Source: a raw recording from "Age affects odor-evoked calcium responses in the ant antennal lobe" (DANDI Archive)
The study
The authors image odour-evoked calcium in the antennal lobe of living clonal raider ants (Ooceraea biroi) to ask whether odour coding differs between two-week-old, nurse-like and two-month-old, forager-like workers. Ants received five general odorants, two alarm pheromones or paraffin oil solvent, with odours at 3% or 48%.

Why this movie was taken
It is one recording of that collection, not chosen for what it shows: a 61-day-old worker given 3% isopropanol, a general odorant, triggered from 2.4 to 7.4 s. GCaMP6s (brighter when calcium rises) is in Orco-positive olfactory sensory neurons, whose axons end in the glomeruli. Right antennal lobe, two-photon; up is lateral, right is anterior, though the picture may be rotated or mirrored. Top row: mean of 4 planes 25-70 µm deep; bottom: mean of 4 planes 85-130 µm deep; glomeruli outside them are missed. Left: fluorescence, contrast set per row. Right: change from the mean of the first 3 volumes (dark grey none, brighter a rise, black a fall). 40 volumes, 1.21 s apart, 0-47.18 s; 0.385 µm per pixel. Planes are aligned in x and y only: depth shifts can cause flicker or mottling, and bleaching slow dimming.

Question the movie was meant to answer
Does calcium in the sensory axons change around the isopropanol stimulus, and if so where, when and for how long?

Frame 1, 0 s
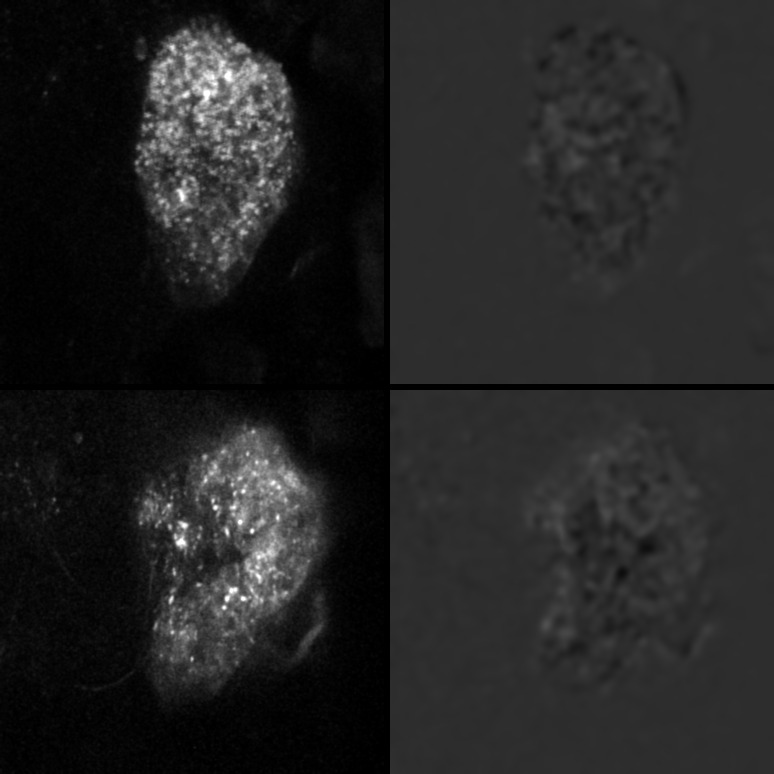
The Orco-positive olfactory sensory neurons have their cell bodies in the antenna and send axons into this antennal lobe, where they end in glomeruli. In flies, neurons expressing the same receptor converge on one glomerulus, where they contact projection neurons, and ants, with 270 to 500 glomeruli, are thought to follow a similar plan (PMC11160473). Projection neurons and local interneurons are not expected to carry the reporter, so within the lobe the movie reads sensory input. When an odorant opens receptor-Orco channels, spikes reach the terminals, calcium enters and GCaMP6s brightens within about a second, then fades more slowly. The experiment asks which terminals, if any, 3% isopropanol recruits in this forager-age worker.

The axons are now at rest, before the odour. Resting GCaMP6s already outlines the lobe: terminals pack the shallower planes densely, while in the deeper planes they surround a dim centre, probably a core of neuropil with few labelled endings. The bright puncta may be axonal swellings or reporter aggregates, and need not mark active sites. Faint puncta and thin processes also lie posterior to the deep lobe, outside its glomeruli; which cells they belong to is not clear. The change maps hold only fine, intermixed rises and falls, with no glomerulus-sized rise; because this volume is part of its own baseline, that mottling most likely reflects noise and slight tissue movement, and sets the level a real response must exceed.

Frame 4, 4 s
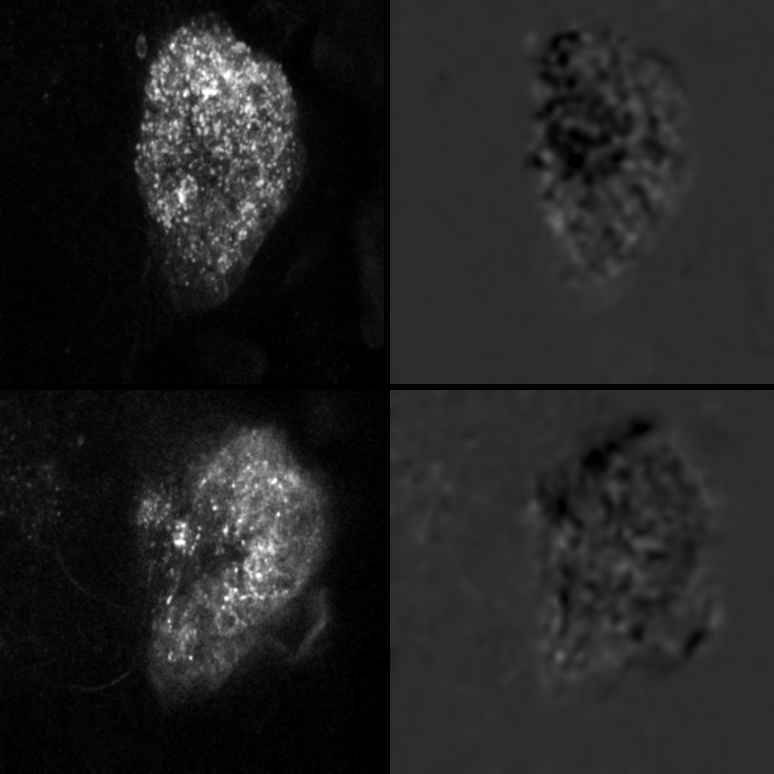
No set of sensory terminals has shown a clear calcium rise about one second after the isopropanol trigger. The resting pattern held through the baseline, and the first volume after the trigger brings mainly patchy falls, in the lateral-posterior part of the shallow lobe and along the lateral edge of the deep planes, with only fine, scattered rises between them.

These falls probably come from the brain shifting, partly in depth, so that different axon segments enter the imaged planes. Rises and falls lie side by side at the scale of single puncta, the deep falls follow the lobe's border, and a fibre beside the lobe dims too. Odour inhibition of spontaneously firing neurons could also lower terminal calcium, but would not readily explain a change in that fibre. The faint processes posterior to the deep lobe are only about 6% above their baseline, too little to interpret. Odour travel to the antenna and slow GCaMP6s kinetics mean a response could still emerge.

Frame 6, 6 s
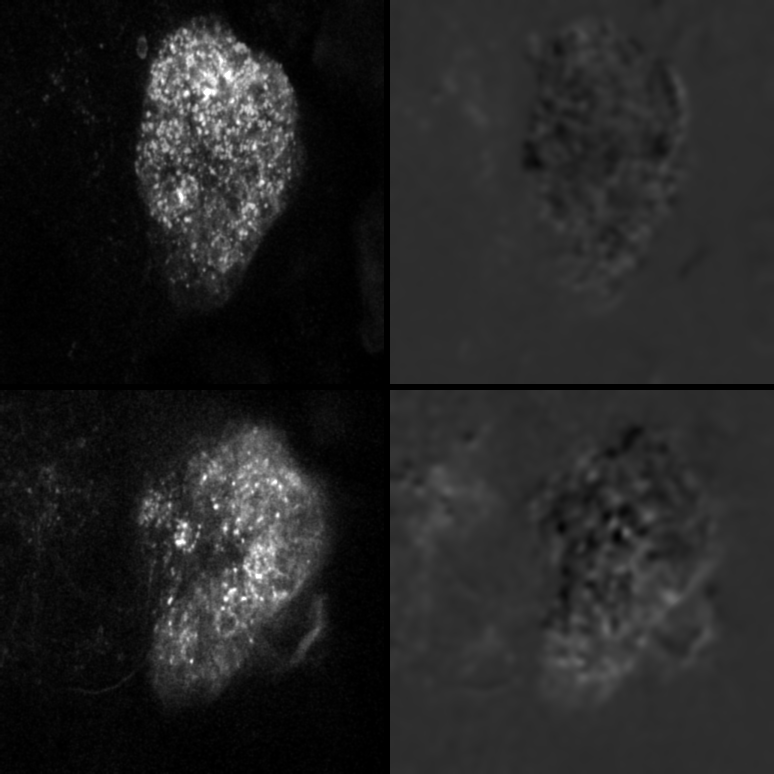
Fine labelled processes posterior to the antennal lobe have lit up about two and a half seconds after the isopropanol trigger, while the terminals inside the sampled glomeruli still show no clear response. Between 4 and 5 s a beaded, branching cluster and a thin process running medially from it became nearly twice as bright in the deep planes, and they remain so at 6 s; scattered beads there also appeared in the shallow planes. Calcium entry fits better than a depth shift, because both depths brightened together and a round labelled body beside the cluster kept its signal. The beads could be varicosities of sensory axons outside the glomeruli or of other neurons that carry the reporter. The timing suits an odour response, but an air puff or a reaction of the ant could also drive them.

Within the lobe, movement still dominates. The strong shallow falls persisted at 5 s and have largely faded, and the fibre beside the anterior-medial lobe went from a fall to a rise and then a thin outline. A weak, diffuse rise of roughly 15-20% in the medial deep lobe merges with a bright rim along the border and accompanies a lateral fall, so displacement probably explains it, though a weak terminal response is possible.

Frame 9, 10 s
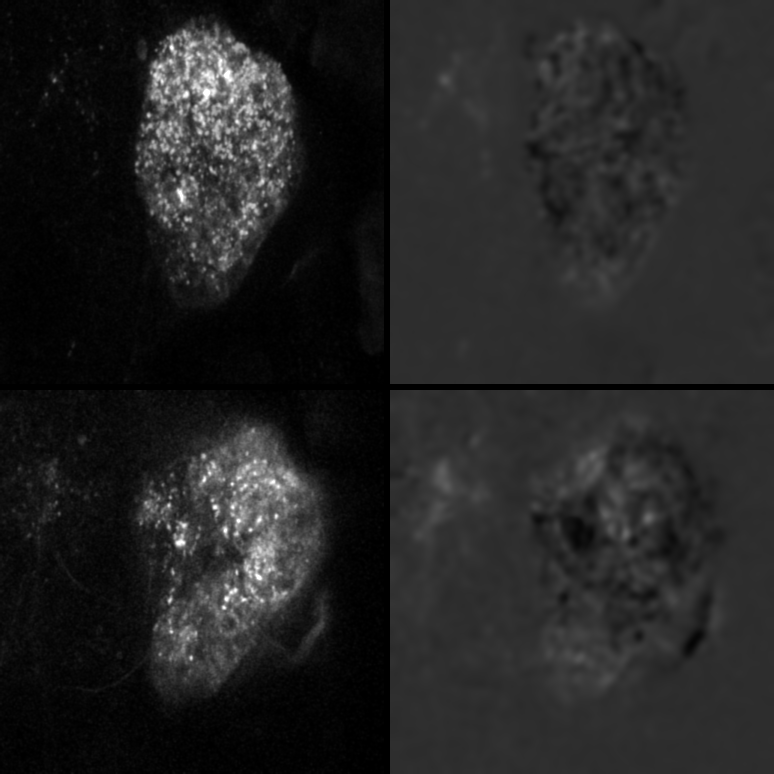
The processes posterior to the lobe are still active about two seconds after isopropanol ended, and the sensory terminals in the glomeruli still show no convincing response. The beaded cluster has held nearly double its resting signal in the deep planes since 5 s, and in the shallow planes it has kept brightening to about the same level. A sustained calcium rise fits this plateau, since it continues while other structures come and go.

The fibre beside the anterior-medial lobe shows that some depth movement continues: at 6 s it was faint in the shallow planes and bright in the deep ones, and now it is visible again in the shallow planes while its deep part has fallen below baseline. Otherwise the lobe is fairly steady. The diffuse medial rise in the deep lobe has weakened and its bright border has gone, as expected if displacement produced both.

A small patch at the lateral-posterior edge of the deep lobe has stayed raised since 7 s. Calcium in one glomerulus's terminals could do this, but a compact fall has deepened medial to it and this edge was already unstable before the odour, so an incoming cluster of bright axon swellings remains as likely. A gradual decay in place would favour calcium.

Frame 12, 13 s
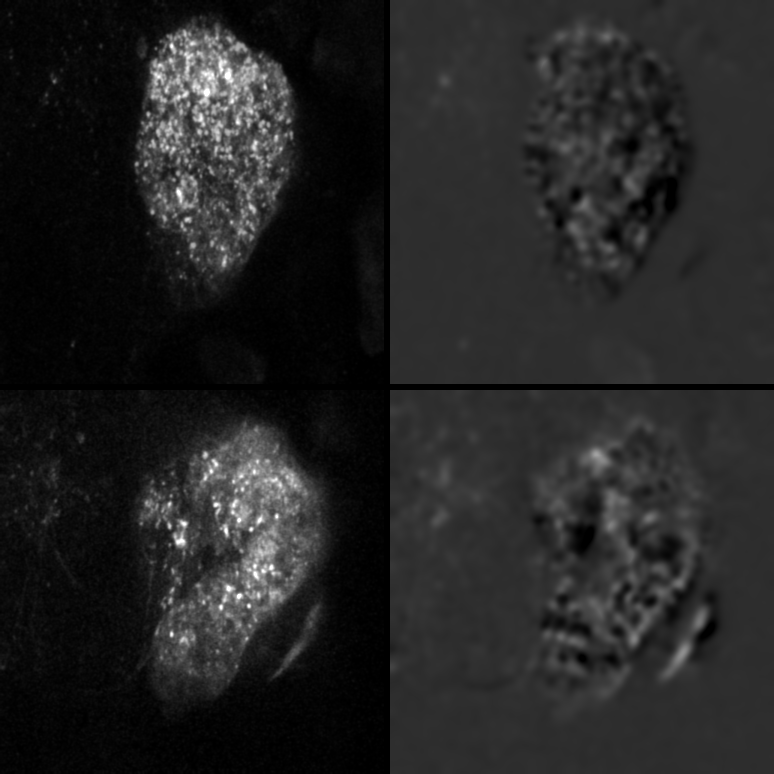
The brain makes an abrupt movement about 6 s after the odour ended, and the sensory terminals still give no convincing isopropanol response. The tissue was fairly quiet at 11-12 s, then in one volume the fibre beside the lobe lengthened in the deep planes and left a bright-dark pair, vanished from the shallow planes, and the medial deep lobe broke into parallel bands of rise and fall. At the same time the shallow lobe's medial tip dimmed. Terminals releasing or taking up calcium would not displace a fibre, so a muscle contraction or other body movement probably pushed the brain sideways and in depth.

The active processes posterior to the lobe pass through this jolt with little change. In the deep planes they are fading gradually, from nearly double to about one and a half times their resting signal, while in the shallow planes they remain about double. Such a smooth course supports a calcium rise that is now beginning to decay.

The lateral-posterior deep patch did not decay; it became more compact and brighter, while the fall medial to it persisted. A brief odour response should be fading by now. Because both were present even when the fibre was near its baseline position at 12 s, a lasting local deformation is likelier, though slow calcium changes there remain possible.

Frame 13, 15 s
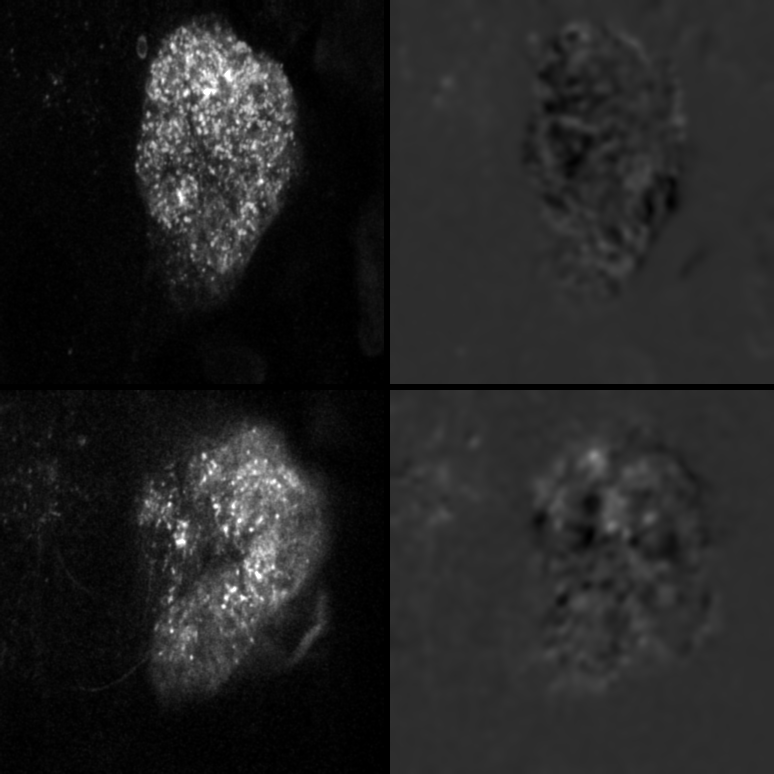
The brain has largely sprung back from its abrupt movement within one volume, about 1.2 s, and the sensory terminals still show no convincing isopropanol response roughly seven seconds after the odour ended. In the deep planes the fibre beside the lobe has shortened and lost its bright-dark pair, and the medial bands of rise and fall have dissolved into fine mottling. Such a rapid return across both fibre and lobe supports displacement over calcium.

The recovery is incomplete: the shallow lobe keeps a fall at its anterior-medial edge and gains a patchy one in its posterior half, while a small ring-shaped structure just outside its lateral-posterior border becomes sharper. The tissue has therefore probably settled at a slightly different depth, rather than those terminals being inhibited. The processes posterior to the lobe do not follow this rebound; they simply continue their slow fade, as a decaying calcium signal would.

The lateral-posterior deep patch and the fall medial to it outlasted the rebound, so the transient movement alone does not explain them. A lasting local deformation remains likelier than prolonged calcium entry, because the pair persists together without clear decay.

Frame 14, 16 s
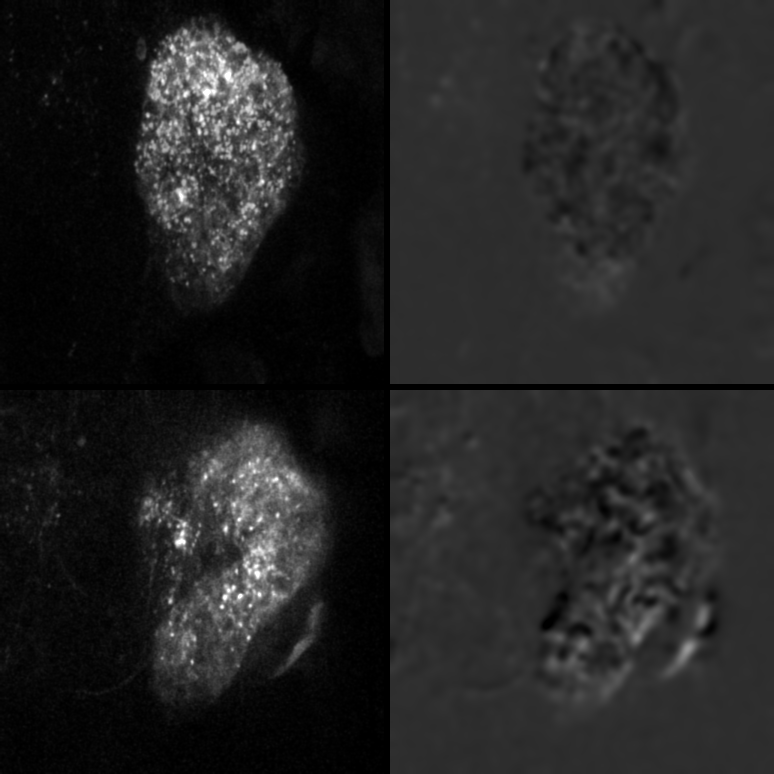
The brain moves abruptly again, about eight seconds after isopropanol ended and two and a half seconds after the first jolt, and the sensory terminals still show no convincing odour response. In the deep planes the fibre beside the lobe lengthens medially and regains its bright-dark pair, while rises and falls form fine alternating bands through the lobe and edge signals along its borders. Terminals changing their calcium would not shift a neighbouring fibre, so repeated muscle contraction or body movement is the probable cause. The shallow medial tip brightens this time instead of dimming, so the tissue probably did not take the same path in depth. The processes posterior to the lobe keep fading without a matching jump.

This movement also tests the lateral-posterior deep patch: within one volume it drops from nearly 40% above baseline to almost nothing, while the fall medial to it weakens. GCaMP6s decay alone is not decisive, since its half-decay in mouse cortex ranges from about 0.4 to 1.8 s depending on preparation (PMC4177405). The coincidence with the jolt, however, strengthens the case that displaced axon swellings made the patch, although terminals moving out of the planes could hide a real signal.

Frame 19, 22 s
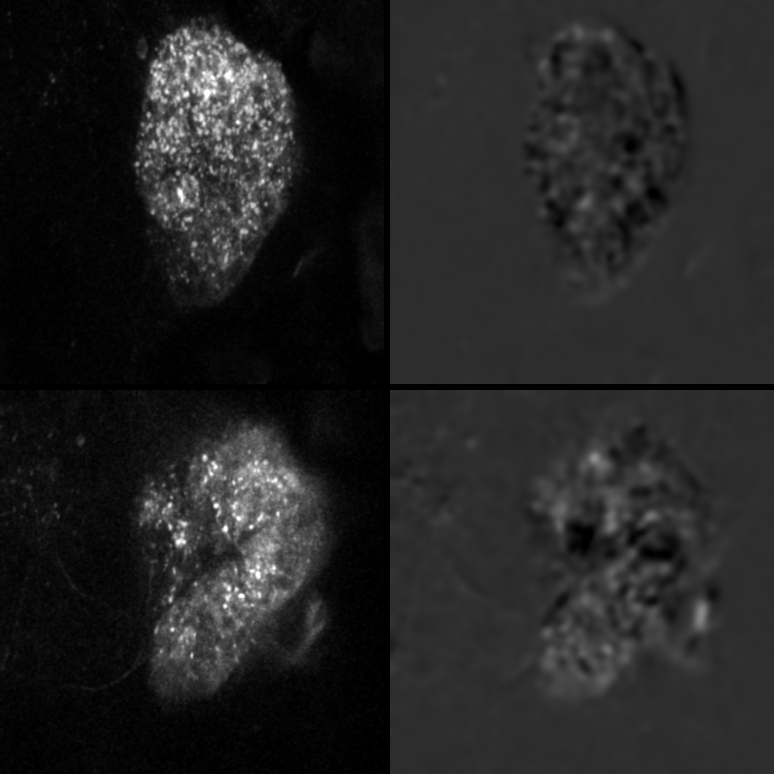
The brain is now rocking between two positions, and the sensory terminals still show no convincing isopropanol response about 14 seconds after the odour ended. At 17 and 19 s the fibre beside the lobe lies long in the deep planes with its bright-dark pair; at 18 s and again now it is short there and reappears faintly in the shallow planes. The axon terminals' apparent changes follow the same alternation. In the second position the deep lobe regains its lateral-posterior patch with the fall medial to it, a second fall anterior to the dim core and a diffuse medial rise, nearly the same pattern both times. The patch is therefore most likely tissue brought into the planes, and the two falls probably mark dim core replacing bright axon swellings.

The processes posterior to the lobe ignore this rocking. Their signal declined steadily and has now returned close to its resting level, first in the deep planes and then in the shallow ones. A single rise that starts during the odour, outlasts it by about 10 s and fades smoothly is what calcium in those processes should look like, and it sets them apart from the flickering lobe. Recurrent body or muscle movement plausibly drives the rocking; a small terminal response hidden beneath it cannot be excluded.

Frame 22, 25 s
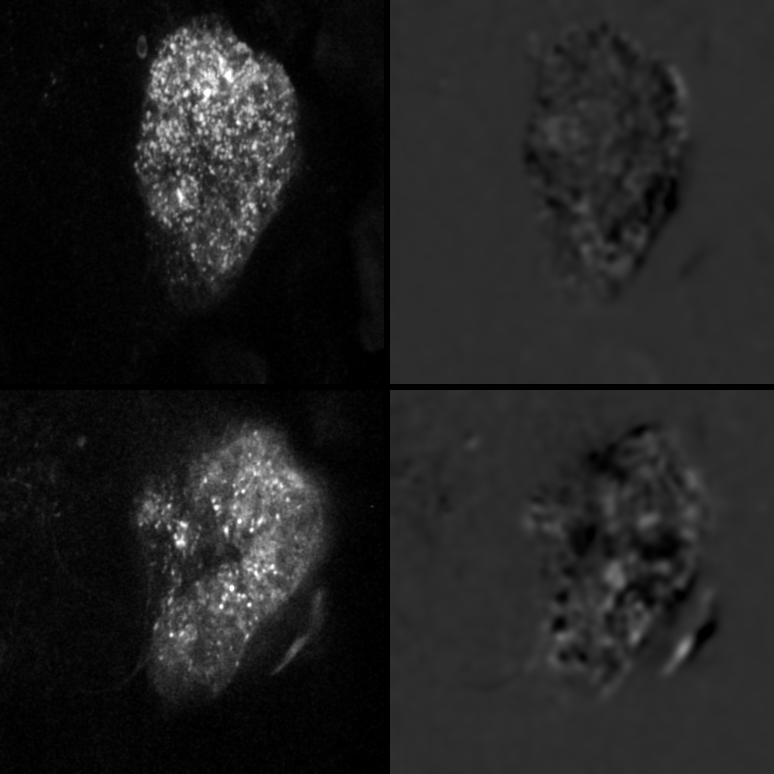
The brain keeps rocking, and the sensory terminals still show no convincing isopropanol response about 18 seconds after the odour ended. The fibre beside the deep lobe lengthens at 23 s, shortens at 24 s and now lies long again with its bright-dark pair, while its shallow part has fallen below baseline. The shallow lobe's medial tip has also dimmed and pulled in. Sampling every 1.2 s could hide faster movement; muscle or haemolymph pumping is a possible driver. The processes posterior to the lobe are back at rest or slightly below it, so their response is over.

The earlier picture of two repeating positions was too simple: the two deep falls beside the dim core persisted at 23 s although the fibre was long, so different parts of the brain probably deform partly independently. The fall anterior to the core has also been deepening gradually since about 13 s, which suggests a slow drift beneath the rocking; lasting calcium decreases could look similar. The deep lobe's diffuse medial rise has broken up, and the lateral-posterior patch has dropped below its baseline, as tissue moving out of the planes would, leaving no glomerulus with a sustained rise.

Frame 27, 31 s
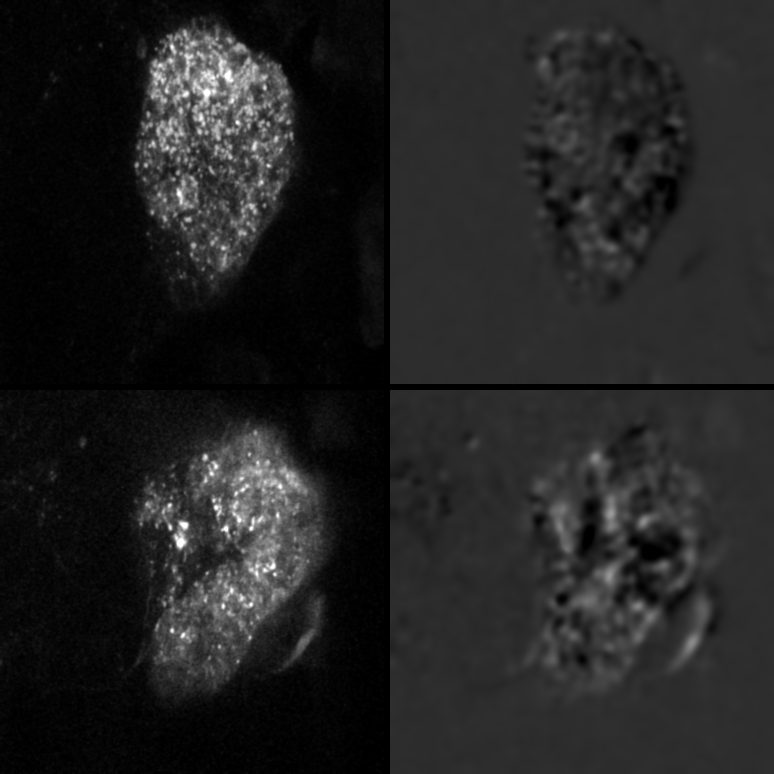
A compact set of terminals on the posterior side of the deep lobe's dim core has begun to brighten about 24 s after isopropanol ended, while the brain keeps moving. The rise lies over the lobe's brightest axon swellings, which had stayed near baseline until 29 s; it is slight at 30 s and about 25% now, although the fibre beside the lobe changed from short to a curved bright strand between these volumes. Spontaneous calcium entry is possible; a small shift of such bright swellings is the alternative.

This is separate from the lateral-posterior patch on the lobe's border, which has returned as it did before with movement. The fibre stayed long through 28 s and shortened towards its baseline shape by 30 s, and the ring-shaped structure outside the shallow lobe has blurred, both signs of changing position and depth.

A compact rise at the medial edge of the dim core, present at 25-27 s, weakened and changed shape but has not gone, and the fall anterior to the core keeps deepening slowly through every fibre position. Their gradual, opposite courses probably reflect slow drift of the tissue, replacing bright swellings with dim core in one place and the reverse in another; sustained calcium changes cannot be excluded.

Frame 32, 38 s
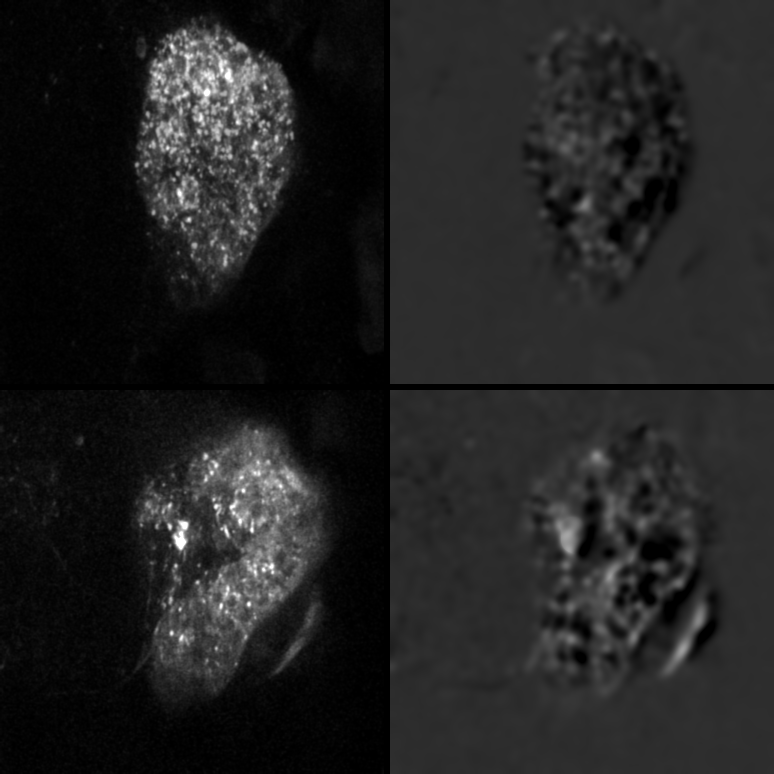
The terminals over the brightest swellings beside the dim core have kept gaining signal, to about 60% above baseline at 35 s, and remain raised about 30 s after isopropanol ended. The rise is compact, about 11 µm across, and climbed over several volumes through quite different brain positions. At 33 s the fibre was short, most of the other rises and falls faded in both depth ranges and the lobe closely resembled its appearance at 15 s, yet this site stood about 40% higher than it had then. In another recording of this ant, ethylpyrazine raised a site of the same size at the same place, so this is probably one glomerulus whose sensory axons are taking up calcium. Spontaneous firing is the simplest cause; the rise began too late for an ordinary isopropanol response, and a slight lasting shift of very bright swellings could add to it.

The brain otherwise keeps moving. From 35 s the fibre is long again with its bright-dark pair, and falls return along the shallow lobe's anterior-medial edge. A small rise in the posterior half of the shallow lobe flickers at 34 and 36 s and nearly vanishes between, which fits changing depth better than calcium.

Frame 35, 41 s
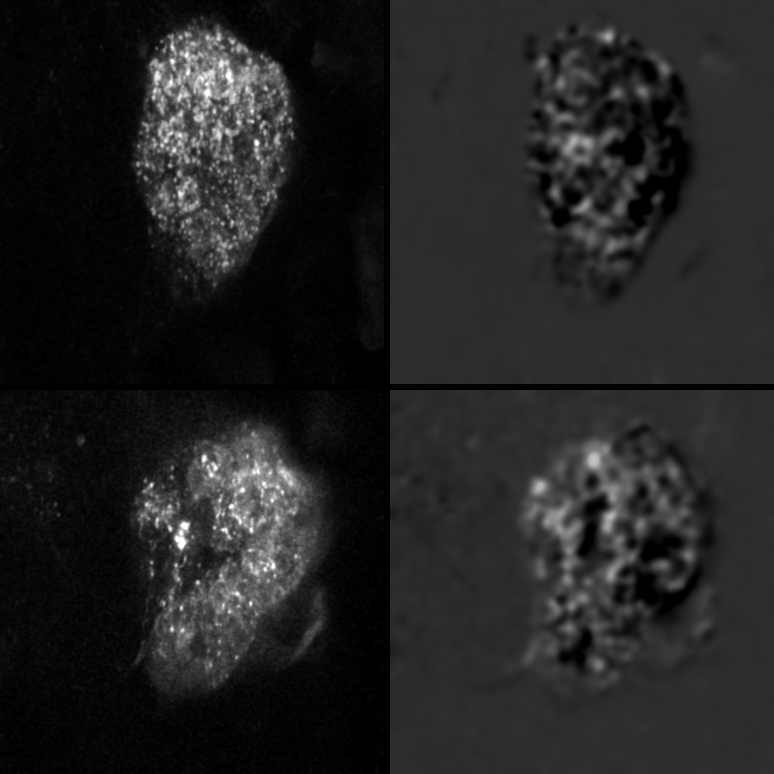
The brain now shifts back and forth from one volume to the next, and the terminals beside the dim core stay raised through it, about 34 s after isopropanol ended. Their compact rise is strongest at 38 and 40 s and narrower at 39 and 41 s, but it never falls below about 40%, so movement modulates a signal that persists. Continued calcium in that glomerulus's terminals still fits best, without any clear link to the odour.

Two bright spots on the deep lobe's lateral and posterior borders behave differently: they stand out at 39 and 41 s and weaken between, the posterior one almost to baseline. The lateral spot lies where the patch seen from 7 s came and went with earlier movements. Axon swellings entering and leaving the planes probably produce both. At 41 s the deep fibre also returns near its baseline shape, while fine axons along the posterior border sharpen, which fits a depth shift.

In the shallow lobe, the rise in its posterior half that flickered at 34-36 s now lasts from 39 to 41 s, at roughly 50%. It appears with coarser mottling throughout the lobe, when the shallow planes least resemble their starting pattern, so displacement is the likelier cause; spontaneous calcium there is possible.

